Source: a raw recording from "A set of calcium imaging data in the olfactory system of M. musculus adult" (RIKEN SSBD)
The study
In vivo two-photon GCaMP imaging of the adult mouse olfactory system, from sensory neurons to mitral/tufted cells. The collection was made to compare activity during nasal airflow with activity during odors at several dilutions.

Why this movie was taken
It is one trial of many, with an increase in nasal airflow (rates unknown) as the stimulus; a sister file in the record has amyl acetate instead. The field is in the olfactory bulb glomeruli; the labelled processes are inferred to be mitral/tufted cell dendrites. GCaMP variant and mouse line are not given. Artificial sniffing, one cycle per 0.6 s (inferred). Stimulus times are not recorded; onset at about 43 s is inferred from other trials of the series, and the end is unknown. Both panels show the same 501 x 24 µm strip. Top, gray: GCaMP fluorescence, brighter when calcium rises. Bottom: dF/F against the mean of 36-41 s: black no change, red +30%, yellow +80%, white +150% or more, blue -25%, cyan -50%. 253 frames, 0.111 s apart, each the mean of 3 scans, from 36.0 to 63.9 s of a 70 s recording. Smoothed; no motion or bleaching correction, so drift, focus change or bleaching can also alter dF/F. It may be uneventful.

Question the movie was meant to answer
Does calcium signal in this strip change when nasal airflow is increased, and if so when, where and in which direction?

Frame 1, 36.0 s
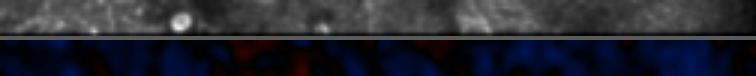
This strip crosses the glomerular layer of the olfactory bulb, where sensory axons carrying the same odorant receptor converge and release glutamate onto mitral and tufted cell dendrites. The GCaMP signal probably reports calcium entering those dendrites during synaptic drive and spiking. The mottled, brighter stretches of neuropil are likely dendritic tufts, and the dimmer stretches the gaps between glomeruli. The bright round profile is probably a cell body, perhaps an external tufted cell, with its high resting fluorescence reflecting either strong expression or raised calcium.

Sensory neurons detect odorants, and in other work many also respond to the mechanical force of airflow. Faster flow could therefore excite some glomeruli, while periglomerular and short-axon cells could inhibit others. The experiment asks which effect reaches these dendrites without an added odor.

The system is now at rest under regular artificial sniffing. Most of the neuropil sits slightly below its 36-41 s mean, with weak, patchy rises mainly between the bright cell body and the smaller bright spot beyond it. No glomerulus-sized stretch is strongly active. The slight dip could be a low phase of the sniff cycle, spontaneous fluctuation or noise; one frame cannot separate these.

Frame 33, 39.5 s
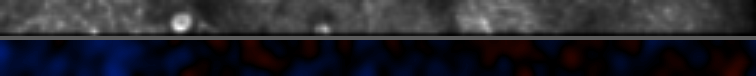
The dendrites are at rest but already follow each artificial sniff, with no sustained, glomerulus-wide calcium response. The neuropil on the far side of the cell body from the small bright spot swings about 3-5% either side of its mean every 0.6 s, and the cell body swings with it. The brightest tuft, beyond the small bright spot, swings by a similar amount slightly later in the cycle. Its dip of about 8% near 39.0 s is therefore one deeper trough in this rhythm, not a response.

Each sniff probably drives sensory input to these glomeruli even at the resting flow; in other work airflow alone excites sensory axons in about half of all glomeruli [PMC13116878]. The neuropil between the cell body and the small bright spot shows no clear rhythm, so resting sniff drive is not shared by every territory. Structures shift far too little to produce swings of this size over a whole territory.

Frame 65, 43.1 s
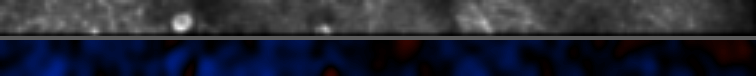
The dendrites have not responded to the stimulus by 43.1 s, its inferred onset, and still only follow the sniff rhythm. The brightest tuft reaches about 8-9% above its mean near 40.6 s and falls to about 10% below at 42.0 and 42.6 s, one sniff apart, before partly recovering. Those dips are deeper and less regular than before, but they are troughs between small peaks, so they are better read as uneven sniff-driven input than as airflow-evoked inhibition.

The far-side neuropil also keeps pulsing, with small peaks near 41.7 and 42.3 s, around a level about 2% lower than its 36-41 s mean. It is not held at the trough of its rhythm, and it is not drifting upward. The cell body and neuropil texture hold their positions, giving no sign of a large focus shift. Weak rises at the dim end of the strip are unreliable, because small fluctuations give large dF/F there.

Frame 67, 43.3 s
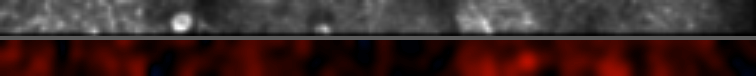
The dendrites along most of the strip gain calcium signal together, in what is probably the first step of an airflow response. At 43.2 s most neuropil sat at a sniff trough, slightly below its mean; one frame later, about 0.1 s, it is above it. The rise is largest in the brightest tuft, where patches reach roughly 20-30%, and in the neuropil beyond it. It is weaker but clear on both sides of the cell body, and small between the small bright spot and the tuft.

The rise begins where the ordinary sniff upswing would, so the extra drive probably arrives with an inhalation. Its size sets it apart: the tuft gains about 19 percentage points in one frame, against at most 8 between frames at rest, and the far side gains 13 against 7. Such a fast, shared rise suggests synchronous sensory input reaching several glomeruli, with synaptic drive and spiking admitting calcium. Persistence over later sniffs would confirm a response to the stimulus.

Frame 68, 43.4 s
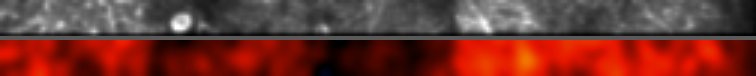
The dendrites keep gaining calcium, and the rise now follows tissue borders. In about 0.1 s, the brightest tuft climbs to roughly 35-40% above its mean, with a patch near 50%, and the neuropil beyond it to about 30%. The far-side neuropil reaches about 20%, and the neuropil between the cell body and the small bright spot almost as much, about 15-20%. Only the stretch from the small bright spot to the tuft lags, at about 7%.

The step at the tuft's edge suggests a glomerular boundary: dendrites on one side probably receive strong, synchronous sensory input, while those on the other receive little or are held back by local inhibition. Structures stay in place, so a focus shift or general brightening explains this poorly.

The rise far exceeds any resting sniff pulse, strengthening the case for an airflow response. The cell body rises less than its neighbours, to about 13%, perhaps because somatic calcium lags or because its resting signal is already high.

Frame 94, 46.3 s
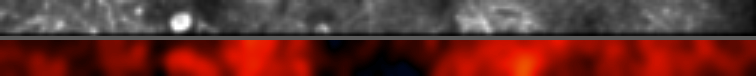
The dendrites now show a sustained, glomerulus-specific calcium response that outlasts several sniff cycles, so an airflow response is now much likelier than one large sniff peak. The brightest tuft climbs to roughly 75-85% above its mean by 44.1-44.4 s and the neuropil beyond it to about 55%; by 46.3 s they have declined to about 30% and 20%. Receptor adaptation, transmitter depletion or growing local inhibition could cause this decline.

The neuropil between the cell body and the small bright spot climbs more slowly, reaching about 45% by 43.9 s and 55% near 44.5 s. Even the stretch from the small bright spot to the tuft rises, but only to about 15%, and a thin oblique process crossing it, probably a dendrite, becomes visible.

The far-side neuropil responds mainly as sniff-locked pulses, peaking at about 35% at 44.1 s and again near 44.6 and 45.3 s, with deep troughs between. Its 12% at 46.3 s follows one such trough, so it has not recovered. The cell body follows these pulses on a higher plateau, near 40% from 44.1 to 45.3 s, consistent with slower clearance in a soma.

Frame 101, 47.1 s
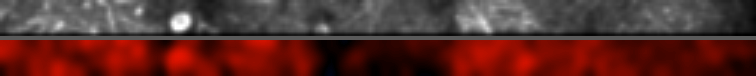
The dendrites are still responding, and different glomerular territories pulse at different phases of the sniff rhythm. The neuropil between the cell body and the small bright spot falls from about 25% above its mean at 46.3 s to about 13% at 46.6 s, is back near 25% at 46.8-47.0 s, then falls again. The repeat matches one 0.6 s sniff. The brightest tuft runs nearly opposite, holding about 30% until 46.6 s, dropping to about 15% by 47.0 s and edging up by 47.1 s.

Glomeruli probably differ in when their sensory axons fire and local inhibition acts; in other work inhalation-linked calcium in mitral/tufted cells varies in latency, more than sensory input timing explains [PMC6597857]. Opposite timing argues against shared movement or brightness changes.

The far-side neuropil peaks near 46.5 and 47.1 s, at about 17%, and falls to about 6% between. The cell body pulses with it, between about 20% and 30%, on a raised level consistent with slow somatic calcium. The stretch before the tuft has settled back to within about 5% of its mean.

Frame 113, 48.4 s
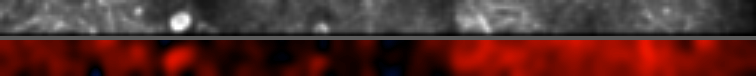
The dendrites are still driven by the sniff rhythm, but the extra calcium is fading unevenly across glomeruli. The neuropil between the cell body and the small bright spot peaks at only about 14% above its mean near 47.4 and 48.1 s, against about 25% at 46.9 s, and is within 5% of its mean by 48.4 s. In that last frame the brightest tuft is at about 21% and the neuropil beyond it at about 19%, half as high again as at 48.2 s. The same opposition appeared at 46.6 s, three sniffs earlier, so the rise is probably a phase-locked peak rather than a new response.

The far-side neuropil also pulses, high near 47.1, 47.7 and 48.3 s and low near 47.4 and 48.0 s. The tuft's pulses keep their height, near 20%, while those of the late territory shrink, so fading is local; adapting sensory input or growing inhibition could cause it. The cell body pulses with the far side between about 14% and 28%, while the stretch before the tuft stays within about 5% of its mean.

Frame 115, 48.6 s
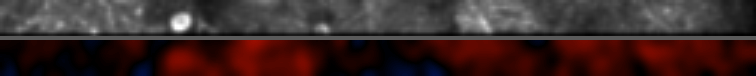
The dendrites hand activity from one set of glomerular territories to another within a single sniff. The far-side neuropil is already past its peak and drops from about 11% above its mean to 1%. The brightest tuft follows, from about 21% to 8%, and the neuropil beyond it falls similarly. Meanwhile, the neuropil between the cell body and the small bright spot climbs from about 5% to 12%, mostly in the last 0.1 s.

This is about three sniffs after its peak at 46.9 s, so it probably marks another phase-locked pulse. The far side and the tuft fall close together although they lie on opposite sides of this late territory. That argues against a simple wave along the strip and favors glomerulus-specific input timing or inhibition. GCaMP decays slowly, so spiking in the falling territories probably slowed before their signal did.

The cell body eases from about 21% to 15%, in step with the far side, so this is a sniff pulse rather than recovery. The stretch before the tuft remains near its mean.

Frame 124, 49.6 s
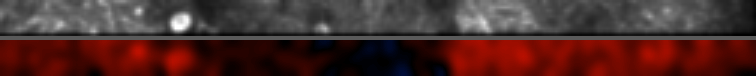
The dendrites are still driven sniff by sniff, and over two cycles the glomerular territories peak in a repeating order. The far-side neuropil rises from near its mean at 48.6 s to about 14% above it at 48.8 s, sinks by 49.2 s and reaches about 17% at 49.5 s. The brightest tuft peaks about 0.1 s later, at 49.0 and 49.6 s, near 18%. The neuropil between the cell body and the small bright spot is highest near 48.7 s, at about 15%, and again, more weakly at about 9%, near 49.3-49.4 s, between the others' peaks.

Fading is now mainly in this late territory, while the other pulses hold at 15-20%, so airflow input probably continues, with local adaptation or inhibition. The cell body swings between about 10% and 23% with the far-side neuropil. Sniff-linked displacement is a fraction of a micrometre: it may add to the cell body's crescent-shaped change, but it is far too small to produce the pulses across the neuropil.

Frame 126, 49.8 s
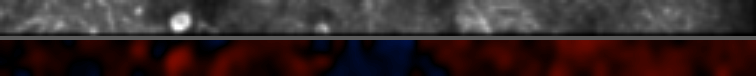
The territories leave their shared peak in the order they reached it. The far-side neuropil falls first, from about 12% above its mean to 2%, mostly within 0.1 s. The brightest tuft still holds about 13% at 49.7 s, then drops to about 5%, while the neuropil beyond it falls to about 7%. The neuropil between the cell body and the small bright spot stays at about 5%: the pulse expected near 49.9 s is at most starting and very weak, in keeping with this territory's fading. The ordered fall supports glomerulus-specific sniff timing rather than the end of the response.

The far-side fall is quick, but the tissue barely moves, so it must be mainly falling calcium reported by a fairly fast indicator. The cell body still carries about 12%, more than the far side, with a lopsided signal.

The stretch before the tuft dips only about 2% below its mean. It carried a sniff rhythm of this size at rest, so the dip needs no active inhibition.

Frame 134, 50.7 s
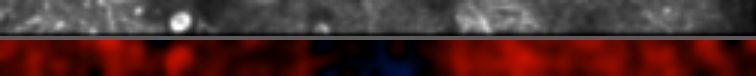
The dendrites complete another sniff cycle in the same order, so the response continues about 7 s after the inferred onset. The far-side neuropil peaks first, at about 11% above its mean near 50.1-50.2 s, and falls by 50.3 s while the brightest tuft still holds about 14%. Both are low at 50.4-50.5 s. By 50.7 s they are back at about 12% and 17%, a repeat close to one sniff, so sensory drive to these glomeruli probably persists.

The neuropil between the cell body and the small bright spot has lost most of its sustained elevation. It dips to about 5% below its mean at 50.3 s, with the others near their peak, and recovers to about 8% above by 50.5 s. Adaptation or local inhibition could have removed the elevation; one small dip does not prove active inhibition.

The cell body again follows the far-side neuropil, at about 10-21%. Displacement is too small to create such pulses, so both probably receive sniff-locked drive of similar timing.

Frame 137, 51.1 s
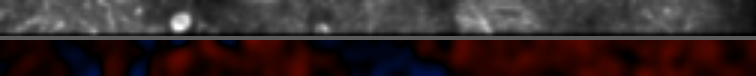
The dendrites finish another sniff pulse in the same order, but their troughs now separate the territories. The far-side neuropil leaves its peak first, falling from about 12% above its mean to 7% by 50.8 s and to 1% by 50.9-51.1 s. The brightest tuft holds about 19% at 50.8 s, then falls to about 6% by 51.1 s.

The far side therefore keeps little calcium between pulses, while the tuft retains some, through stronger input or slower clearance. The neuropil between the cell body and the small bright spot stays almost flat at about 5-6%, so its late pulse is not evident in this cycle.

The cell body falls from about 20% to 9% with only a slight lag behind the far side and stays above it, as expected of a soma with the same sniff timing but slower clearance. The stretch before the tuft stays within about 2% of its mean.

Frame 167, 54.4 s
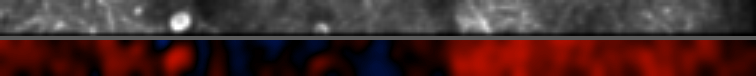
The tuft and far-side dendrites are still driven at each sniff about 11 s after the inferred onset, with no clear recovery. Five to six pulses pass at 0.6 s intervals. The far-side neuropil peaks at about 12-15% above its mean and falls to about 2% between peaks; the brightest tuft peaks about 0.1 s later, usually at 14-17%. The tuft's level of 19% at 54.4 s is the high point of one such pulse, only slightly above the others. The response has therefore reached a plateau: average calcium in the tuft stays near 10%, and the early adaptation has largely stopped.

The neuropil between the cell body and the small bright spot averages only about 4% above its mean. It still pulses weakly at its own phase, near 10% at 52.3 and 52.9 s and at or below its mean when the others peak.

The cell body follows the far side, at about 9-21%. The stretch before the tuft stays within about 3% of its mean.

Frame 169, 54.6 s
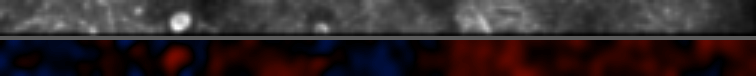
The dendrites empty from a sniff peak in the established order, as one more cycle of the continuing rhythm. The far-side neuropil leads, dropping from about 8% above its mean to 3% in 0.1 s, then to slightly below it by 54.6 s. The brightest tuft eases from about 19% to 14% and then 8%, while the neuropil beyond it falls from about 14% to 4%. Calcium therefore outlasts the pulse best in the tuft itself, probably through later or stronger input or slower clearance.

The neuropil between the cell body and the small bright spot sits just below its mean, then rises to about 3% as the others fall. Its late phase survives, though barely.

The cell body also falls, from about 17% to 8%, so it pulses with the far side but stays above it. That is consistent with shared sniff timing and slower somatic clearance. The stretch before the tuft remains about 2% below its mean.

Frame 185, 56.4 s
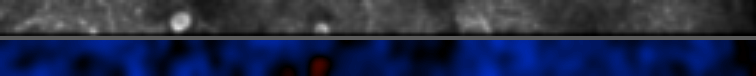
The dendrites lose the extra airflow-driven calcium, about 12 s after the inferred onset. They give one more ordinary pulse at 54.9 s, with the far-side neuropil about 12% and the brightest tuft about 16% above their means. One sniff later, near 55.4-55.5 s, the tuft only reaches its mean and the far side about 6% above it. Peaks shrink at matching phases and troughs deepen too, so sniff timing alone cannot explain the fall; the increased airflow has probably ended near 55.2 s. In an amyl acetate trial of the same field the response ended at the same time, which fits a fixed stimulus of about 12 s, or 20 sniffs.

Small peaks near 55.4 and 56.0 s show that sniff-locked input continues at lower gain. By 56.4 s the tuft is about 13% below its mean and the far-side and late territories about 8%, lower than their usual resting troughs. Adapted sensory neurons or lingering local inhibition could cause this undershoot. The stretch before the tuft also falls, by about 6%, so a slight focus change or bleaching could add a little. The cell body is about 8% below its mean.

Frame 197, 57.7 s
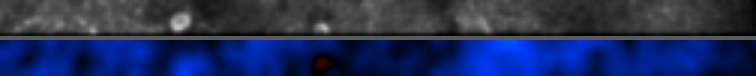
The brightest tuft's dendrites sink further below their resting calcium level after the airflow response, so this is a lasting undershoot rather than one low sniff phase. Their signal goes from about 10-15% below its mean at 56.4 s to about 20-25% below by 57.0 s, and stays low through 57.7 s, about two sniffs in all without a pulse above the mean. Neuropil just beyond the tuft joins more patchily.

The stretch before the tuft stays only about 5-10% below its mean, restoring the sharp border seen during the response. The deepest loss therefore falls in the strongest responder, which weakens the focus-change explanation and favors glomerulus-specific sensory adaptation or lingering presynaptic or local inhibition, removing part of the ordinary sniff-driven calcium.

The far-side and late territories fluctuate around 10-15% below theirs, with any remaining rhythm weak. The cell body now falls below its mean too, but mostly along one side, so slight movement probably contributes.

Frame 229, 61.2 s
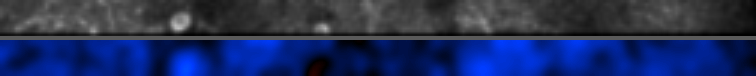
The brightest tuft's dendrites stay below their resting calcium level, with no clear easing. Their signal averages about 20% below its mean throughout, so the undershoot has lasted about 5 s. That fits slow recovery from sensory adaptation or presynaptic inhibition better than a brief synaptic effect. In other work, habituation after a 30 s odor came from reduced sensory neuron input and took minutes to recover [PMC4585128].

Sniff-driven pulses persist on this low level. The tuft rises to about 14% below its mean at 60.2 and 60.9 s and falls back to about 22% between, and the far-side neuropil pulses slightly ahead of it by about 4-7%. The glomeruli are still driven at each sniff, but with less calcium in total.

The stretch before the tuft stays nearest its mean, about 5-6% below, keeping the border sharp and arguing against uniform bleaching. In an amyl acetate trial of the same field, where the tuft was not excited, its signal was near its mean at these times, so the loss here follows activity. The late territory holds about 14% below.

The cell body declines further, to about 20% below its mean, across its whole extent, so its calcium has probably fallen too; uneven loss and a lopsided flicker at the small bright spot show that slight drift adds to it.

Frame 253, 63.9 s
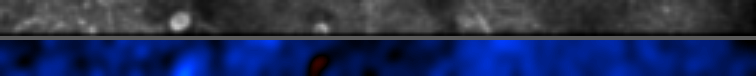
The dendrites remain below their resting calcium level when the movie ends, about 20 s after the inferred onset, so recovery is incomplete. The brightest tuft averages about 18% below its mean with no pulse above it.

Sniff-locked input persists at reduced strength. The far-side neuropil and the tuft keep swinging by about 4% every 0.6 s, far side slightly first, against about 7-8% before the stimulus. The neuropil between the cell body and the small bright spot stays about 14% below its mean with no clear rhythm, as it had none at rest.

The stretch before the tuft stays only about 6% below its mean. In an amyl acetate trial of the same field, the unexcited tuft ended about 6% below, so bleaching or slow drift could account for a loss of that order, but not for the tuft's. Adaptation or lingering inhibition in the responding glomeruli remains likelier.

The cell body stays about 18% below its mean as a whole, more along one side, while one flank of the small bright spot brightens. A sideways drift of about 0.4 µm explains the unevenness, but not the loss of total signal, so somatic calcium probably fell as well.

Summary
In the olfactory bulb, sensory axons drive mitral/tufted dendrites within glomeruli, local interneurons restrain them, and GCaMP reports the resulting calcium. From 36 to 43.2 s these presumed dendrites were near rest, but the far-side neuropil and brightest tuft already pulsed by about 7-8% with each 0.6 s sniff. From 43.3 s calcium rose across most of the strip. The tuft peaked near 75-85% above its mean at 44.1-44.4 s, and the neuropil between the cell body and small bright spot climbed more slowly to about 55% by 44.5 s. The stretch before the tuft rose only to about 15%.

The response then adapted to a plateau by about 49 s, averaging about 8% in the far side and 10% in the tuft, with sniff pulses at territory-specific phases. The last full pulse came at 54.9 s. Calcium fell below rest by 56.4 s; the tuft reached about 20% below its mean by 57.0 s and was still about 18% below at the end, while weaker sniff pulses persisted. Sensory adaptation or lingering inhibition probably contributed.

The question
Yes for a change, with its cause inferred. Calcium signal rises from 43.3 s in most of the strip, strongest in the tuft and the neuropil beyond it; the rise exceeds any resting sniff pulse. The 43.3-46.3 s frames show this; those at 49.6 and 54.6 s show the weaker, uneven plateau. The stretch before the tuft shows only a small early rise. After about 55.2 s the direction reverses, and the signal is below rest across most of the strip at 63.9 s. An amyl acetate trial of the same field starts and ends at the same times but leaves the tuft unexcited, or slightly lowered, so the tuft's rise here depends on the stimulus rather than on recording time. Stimulus times are still inferred, this is one trial, and there is no trial without a stimulus. Movement was a fraction of a micrometre, too small to explain the territory-wide signals; in the amyl acetate trial the tuft ended only about 6% below its mean, so bleaching can explain only part of the late decrease.

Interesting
1. Neighbouring territories pulse at different sniff phases. The tuft follows the far side by about 0.1 s, at rest as well as during the response, while the neuropil between them next to the cell body peaks roughly 0.4 s after the far side. This could reflect receptor-specific input timing or local inhibition. Confidence in the phases is fairly high; less in the cause. Sniff-triggered averages over many trials, with and without GABA receptor blockers, would test it.

2. Territories adapt to different extents. Between 44-45 s and 51-55 s the far side keeps about 30% of its mean elevation, the tuft about 15% and the neuropil between the cell body and small bright spot about 8%. Airflow-sensitive inputs may adapt at different rates. I am fairly confident of the difference, less of its cause. Imaging sensory axon terminals beside dendrites during airflow steps of known length would separate receptor adaptation from bulb inhibition.

3. The deepest neuropil undershoot falls in the strongest responder and lasts at least 7 s. In the amyl acetate trial the tuft showed no such undershoot, rising slightly above its mean after the odor, which makes bleaching an unlikely main cause. Undershoot is not simply proportional to response, though: the far side fell equally in both trials despite a response over twice as large to the odor. It could be adaptation or presynaptic inhibition that lowers the next response. Confidence is moderate. A calcium-insensitive reference fluorophore would exclude focus change; paired airflow pulses and GABA-B blockade would test the mechanism.

